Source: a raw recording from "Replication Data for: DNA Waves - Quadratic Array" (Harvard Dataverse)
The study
Cell-free polymer physics, with no cells or enzymes. Solutions of purified, fluorescently stained DNA are driven by pressure through a square array of fixed micropillars and filmed. DNA length (1 to about 166 kbp), concentration, buffer and pressure vary between recordings, to compare how the solutions flow.

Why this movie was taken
It is one of a pressure series (10, 25, 50, 100 and 1000 mbar) with the same short DNA: 5 kbp, 422 ng/uL, 5x TE with beta-mercaptoethanol (3%, inferred). Here the nominal pressure is 25 mbar; when it was switched on or off is unknown. Single widefield fluorescence view, 10x, mid-array (inferred). Grey is DNA-bound dye (YOYO-1 per the paper); brightness roughly follows local DNA amount and illumination. Pillars (about 18 µm pitch) and walls are dark. About 1.60 µm/pixel (inferred). 225 consecutive raw frames, 101.7 ms apart, exposure 100 ms, covering 48.53 to 71.32 s of a 120 s recording. Contrast is fixed for this movie (gamma 0.8) and not comparable with others. Flow direction is not recorded, fluid can pass several pillars between frames, and single molecules are not resolved. The excerpt was not chosen for its content and may be uneventful.

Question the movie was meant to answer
At this pressure, is the DNA fluorescence between the pillars uniform and steady, or does it vary in space or time?

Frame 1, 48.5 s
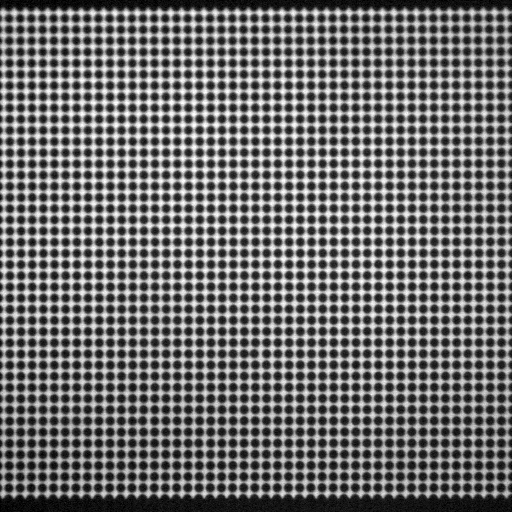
The system is a cell-free solution of 5 kbp DNA filling a square lattice of fixed pillars between two side walls. Each molecule is about 1.7 µm long when stretched out, but at rest thermal motion should fold it into a coil a few tenths of a micrometre across, far smaller than the gaps. At 422 ng/µL I estimate one to two times the overlap concentration, since 48.5 kbp DNA at a similar concentration is about four times above its own (PMC10893274) and shorter coils fill less space. Neighbouring coils therefore barely overlap and should not entangle. Pressure pushes the solution through repeated constrictions, where shear and extension can stretch the coils; entropy pulls them back, probably within milliseconds to tens of milliseconds. In related work, long, concentrated DNA in square arrays forms device-scale concentration waves (PMC10893274). The test here is whether short DNA at a nominal 25 mbar does the same.

At this moment YOYO-1 fluorescence fills every gap, without narrow bands or accumulation around particular pillars, but it is not level across the channel: it is about a fifth weaker near one side wall than at its broad peak. Uneven light probably explains only part of this. In the sister recordings of the same field the brightness along the channel has nearly the same shape, within 1 to 2%, whereas the profile across it differs by 10% or more, so the DNA itself is probably less concentrated on that side. One frame cannot show whether the solution is flowing, or how stretched its molecules are.

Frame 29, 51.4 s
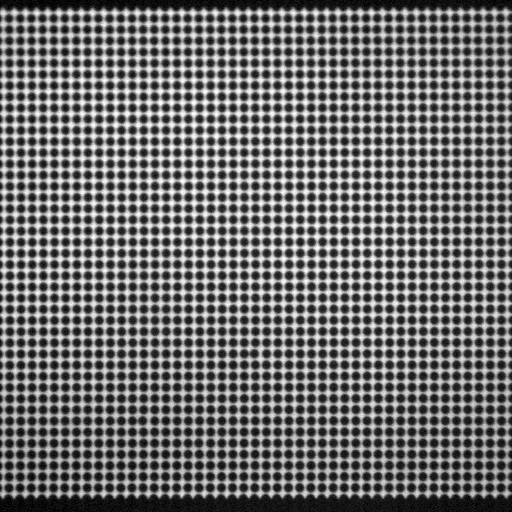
The DNA keeps its distribution over these 2.9 s: no band, depleted patch or build-up beside pillars appears or travels through the array, and the broad difference across the channel stays. Diffusion alone could not have smoothed away a disturbance. A 5 kbp coil probably diffuses at about 1 µm²/s, so it would need a minute or more to cross one pillar spacing, and any unevenness spanning several pillars would outlast this interval unless flow carried it away. More likely, nothing is concentrating the DNA on the scale of a few pillars. If the solution is moving, its short coils probably relax too quickly, and store too little elastic stress, to drive concentration waves at this pressure.

The steady pattern does not show whether the solution is flowing, since a solution that is uniform along the channel looks the same moving or still. The 100 ms exposure could also smear out faster, pore-sized fluctuations. Overall brightness is nearly constant: mid-channel fluorescence falls by only about 0.2%, so any bleaching is slight or offset by fresh DNA arriving.

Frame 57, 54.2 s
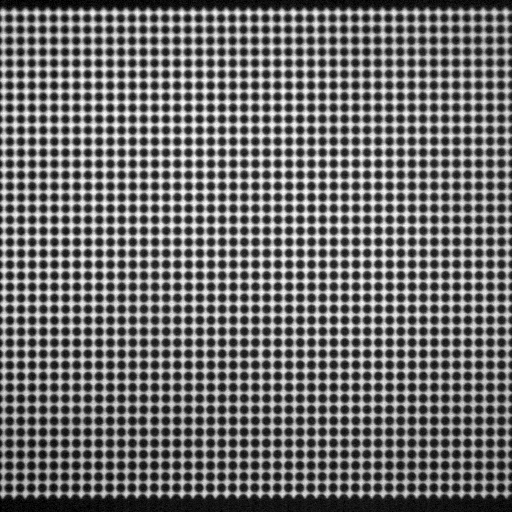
The DNA solution did not visibly change: YOYO-1 fluorescence between the pillars keeps the same pattern. Small fixed differences of about 2% from gap to gap mostly recur in sister recordings of this device, so they reflect the pores and their imaging rather than clumps of DNA. After 5.7 s there is still no sign of concentration bands slowly building up, as might be expected if elastic stress in the coils were feeding an instability.

The 100 ms exposure limits this conclusion less for broad waves than for pore-sized fluctuations. A band many pillars wide would be blurred away only if it travelled about its own width within one exposure; slower ones should show unless their contrast is very weak. The DNA also forms no growing bright rims on the pillars, so there is no evidence of it sticking or accumulating there. Both findings fit short coils that relax quickly and stay mixed, but a solution at rest would look the same.

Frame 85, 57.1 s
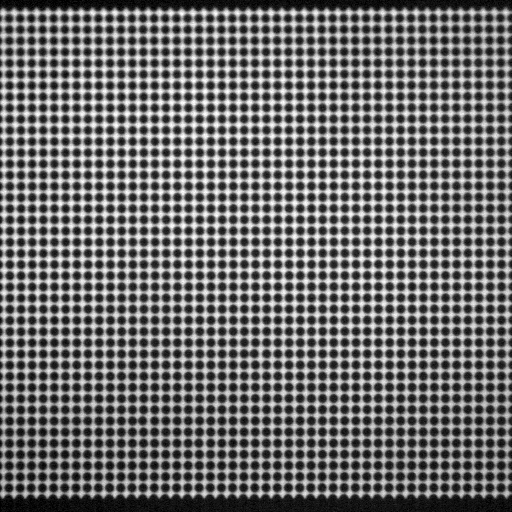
The DNA solution did not visibly change: its YOYO-1 signal keeps the same broad profile across the array, with no band, depleted patch or accumulation forming between the pillars or along the side walls. Under this stable pattern a faint trend is emerging, because mid-channel fluorescence is now about 0.5% below its starting level while the lanes beside both walls have hardly changed.

The interval also adds time. At my estimated relaxation time of milliseconds to tens of milliseconds, the 8.6 s watched so far is hundreds of times longer than a coil needs to recover its shape. If the solution is flowing steadily, its molecules have probably already settled into a repeating cycle of slight stretching and recoiling, so slow stretching of individual coils is an unlikely reason for the absence of waves. A collective instability could still grow more slowly, over the time fluid takes to cross many pillars, and this interval does not exclude that. Nor does it show whether the solution is moving.

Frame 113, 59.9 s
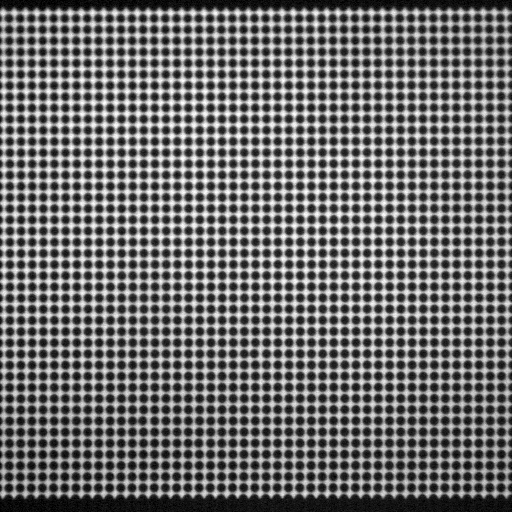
The DNA solution did not visibly change: over these 2.8 s its YOYO-1 pattern stays fixed, and no band or depleted patch appears, passes through or fades again between the pillars.

A flow-speed estimate helps to explain this. In the sister recording of the same DNA at 100 mbar, bright particles travel along the pillar lanes at about 140 to 190 µm/s. If speed scales with pressure, this solution would move at only a few tens of micrometres per second, two or three pillar spacings each second. The measured relaxation time of 48.5 kbp DNA, 1.43 s (PMC10603618), scales to a few tens of milliseconds for 5 kbp. With necks a few micrometres wide, flow would then deform the coils somewhat more slowly than they recover, so they probably stay close to their resting shape and store little stress from one pore to the next. No such particle crosses the field here to check the speed, so this remains an estimate.

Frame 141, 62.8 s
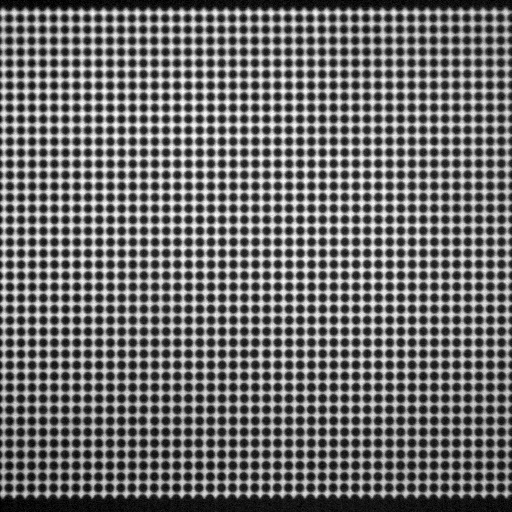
The DNA solution did not visibly change: over this 2.9 s its YOYO-1 pattern between the pillars is the same, including mid-array, and nothing moves through it beyond noise.

Steady flow would not by itself disturb this pattern. An incompressible liquid carrying evenly mixed DNA delivers the same concentration to every pore along its path, so waves require the molecules to migrate relative to the solvent or the incoming solution to be uneven. A lasting difference between lanes, such as the weaker signal toward one wall, could be inherited from upstream and carried along without any instability. In other polymer solutions, differences in elastic stress can drive migration, while osmotic pressure opposes it. Here I estimate an elastic stress scale of only a few tenths of a pascal for weakly stretched 5 kbp chains, with a similar osmotic pressure from the chains alone and more from the DNA's small ions. That balance probably favours staying mixed, although strongly stretched chains would store more stress. A fixed concentration pattern also does not exclude fluctuations in velocity or stretching, which this dye signal would not reveal.

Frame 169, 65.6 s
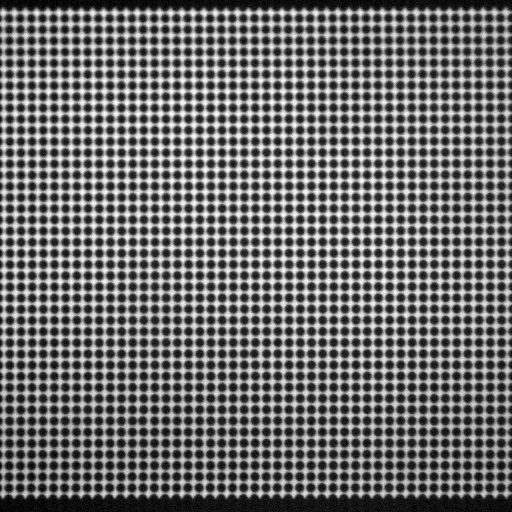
The DNA pattern did not visibly change over these 2.9 s: the YOYO-1 signal shows no travelling band, depleted patch or bright clump.

The signal is, however, slowly weakening. After about 17 s mid-channel fluorescence is some 0.7 to 0.8% lower than at the start, a loss too small to see by eye, while the lanes beside both side walls are almost unchanged. Lamp drift should dim every lane alike, and bleaching of still DNA should not spare both walls, so neither alone explains this. The incoming solution may be becoming slightly more dilute, reaching the wall lanes later, or the liquid layer may be thinning slightly where the side walls do not hold the roof; both are guesses. At a few tens of micrometres per second, fluid would need roughly 20 s to cross this field, about 0.8 mm wide, so fresh DNA would replace exposed DNA only slowly. Beta-mercaptoethanol slows photobleaching in other YOYO-stained samples, which may help keep the loss small. The absence of clumps suggests the DNA is not aggregating on a resolvable scale, although light-induced nicking or breakage of individual molecules would go unseen.

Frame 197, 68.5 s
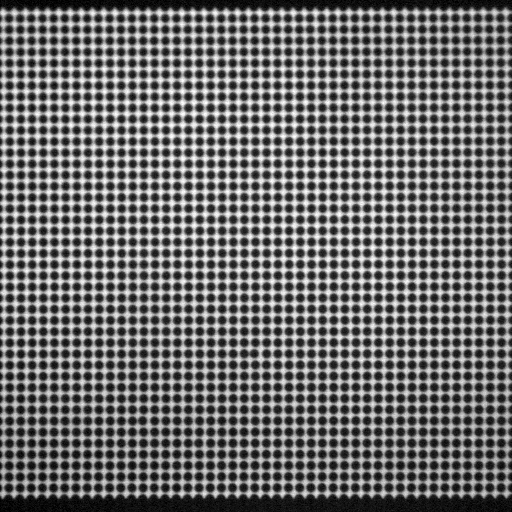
The DNA solution did not visibly change: over these 2.9 s its YOYO-1 signal keeps the same profile from wall to wall, and no band or depleted patch forms or passes between the pillars. The faint mid-channel weakening continues, reaching about 0.9%.

The DNA's small ions probably help it to stay mixed. Its phosphates hold them nearby to balance their charge, so crowding the DNA also costs ion entropy. With a few tens of millimolar salt, as I would expect in 5x TE, I estimate that this adds roughly 1 to 2 Pa to the osmotic pressure, several times the few tenths of a pascal stored by weakly stretched coils. That resistance to concentrating the DNA would help keep it mixed if the solution is flowing, although strongly stretched chains could still shift the balance. The absence of bands fits this explanation but does not test it, since a stationary solution would look the same.

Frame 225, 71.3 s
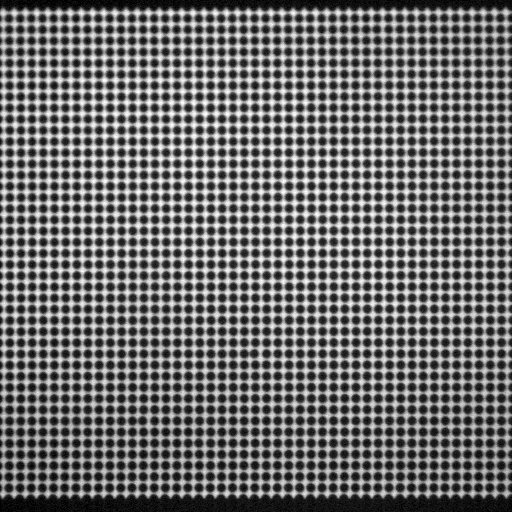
The DNA solution did not visibly change: through this last interval no band or depleted patch forms, travels or clears between the pillars. For these 22.8 s, then, the DNA fluorescence is free of waves at the resolvable scale. It is not perfectly level or constant: it stays about a fifth weaker toward one side wall, and its mid-channel level has slipped by about 1% while the lanes beside both walls have hardly changed.

If the solution is flowing, chain length probably explains much of this stability. Polymer theory predicts that a coil's relaxation time rises roughly as length to the power 1.5 to 1.8, so 166 kbp DNA, about 33 times longer, should take a few hundred times longer to recover, and longer still once entangled. Such molecules could carry stress from one pore to the next, which 5 kbp coils probably cannot do unless the flow is much faster. This movie alone cannot confirm that, because no tracer shows whether the solution moves. The sister recordings support it: at 100 mbar particles show the same DNA flowing, yet no wave pattern is visible there, nor in the excerpt at 1000 mbar.

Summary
This is a cell-free solution of 5 kbp DNA, whose coils are probably a few tenths of a micrometre across and barely overlap at this concentration. Pressure-driven flow through the necks between pillars would stretch the coils, and entropy would pull them back, probably within milliseconds to tens of milliseconds. In related work, long, concentrated DNA forms device-scale concentration waves in such arrays (PMC10893274).

Here the DNA pattern at 48.5 s was visibly unchanged until 71.3 s. YOYO-1 fluorescence filled every gap, and no band, depleted patch, clump or bright pillar rim formed or travelled. The signal was about a fifth weaker toward one side wall, and mid-channel it slipped steadily by about 1%.

If the solution was flowing, it probably moved at only a few tens of micrometres per second, judging from particles at 100 mbar. Short coils would then stay near their resting shape and store too little stress to link neighbouring pores, while osmotic pressure from the DNA and its small ions opposed any concentrating. A stationary solution would look the same, so the movie tests neither explanation.

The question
At nominal 25 mbar, the DNA fluorescence is free of waves and steady to about 1%, but not fully uniform. A broad difference of about a fifth lies across the channel. Gap-to-gap differences of about 2% are fixed and mostly recur in other recordings of the device, so they are not DNA clumps.

The movie answers clearly for concentration waves during these 22.8 s: a regular travelling band spanning the channel should have been detectable even at about 0.1% contrast. It answers only partly overall: pore-sized fluctuations faster than the 100 ms exposure could be missed, and the rest of the 120 s recording was not seen. It does not show whether the solution was flowing, so it cannot establish that flow under pressure is stable.

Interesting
First, the weaker signal toward one wall is probably partly a real DNA difference. In sister recordings of the same field the brightness along the channel keeps nearly the same shape, but the profile across it differs by 10% or more, which fixed illumination would not produce. Side-by-side lanes may carry slightly different DNA concentrations from upstream, and diffusion would take hours or longer to level them. My confidence is moderate, because the lamp or optics could have been changed between recordings. Imaging a uniform free dye in the same device would decide.

Second, the signal weakened by about 1% mid-channel but hardly at all within the lanes next to both walls, recovering over roughly 90 µm from each wall. That pattern argues against lamp drift or bleaching of still DNA as the only cause. A slow change in the incoming solution, or slight thinning of the liquid layer away from the walls, could produce it, but I am unsure which. Repeating with the pressure on and off, with a free dye as reference, would separate these causes.

Third, no bright rims grew on the pillars and no clumps appeared. DNA therefore probably neither stuck heavily nor aggregated on a resolvable scale, although a thin adsorbed layer would be lost in blur. Sister recordings at 100 and 1000 mbar do contain bright moving particles, so they would probably have been seen here. Rinsing with dye-free buffer and imaging at high magnification would reveal any remaining DNA.

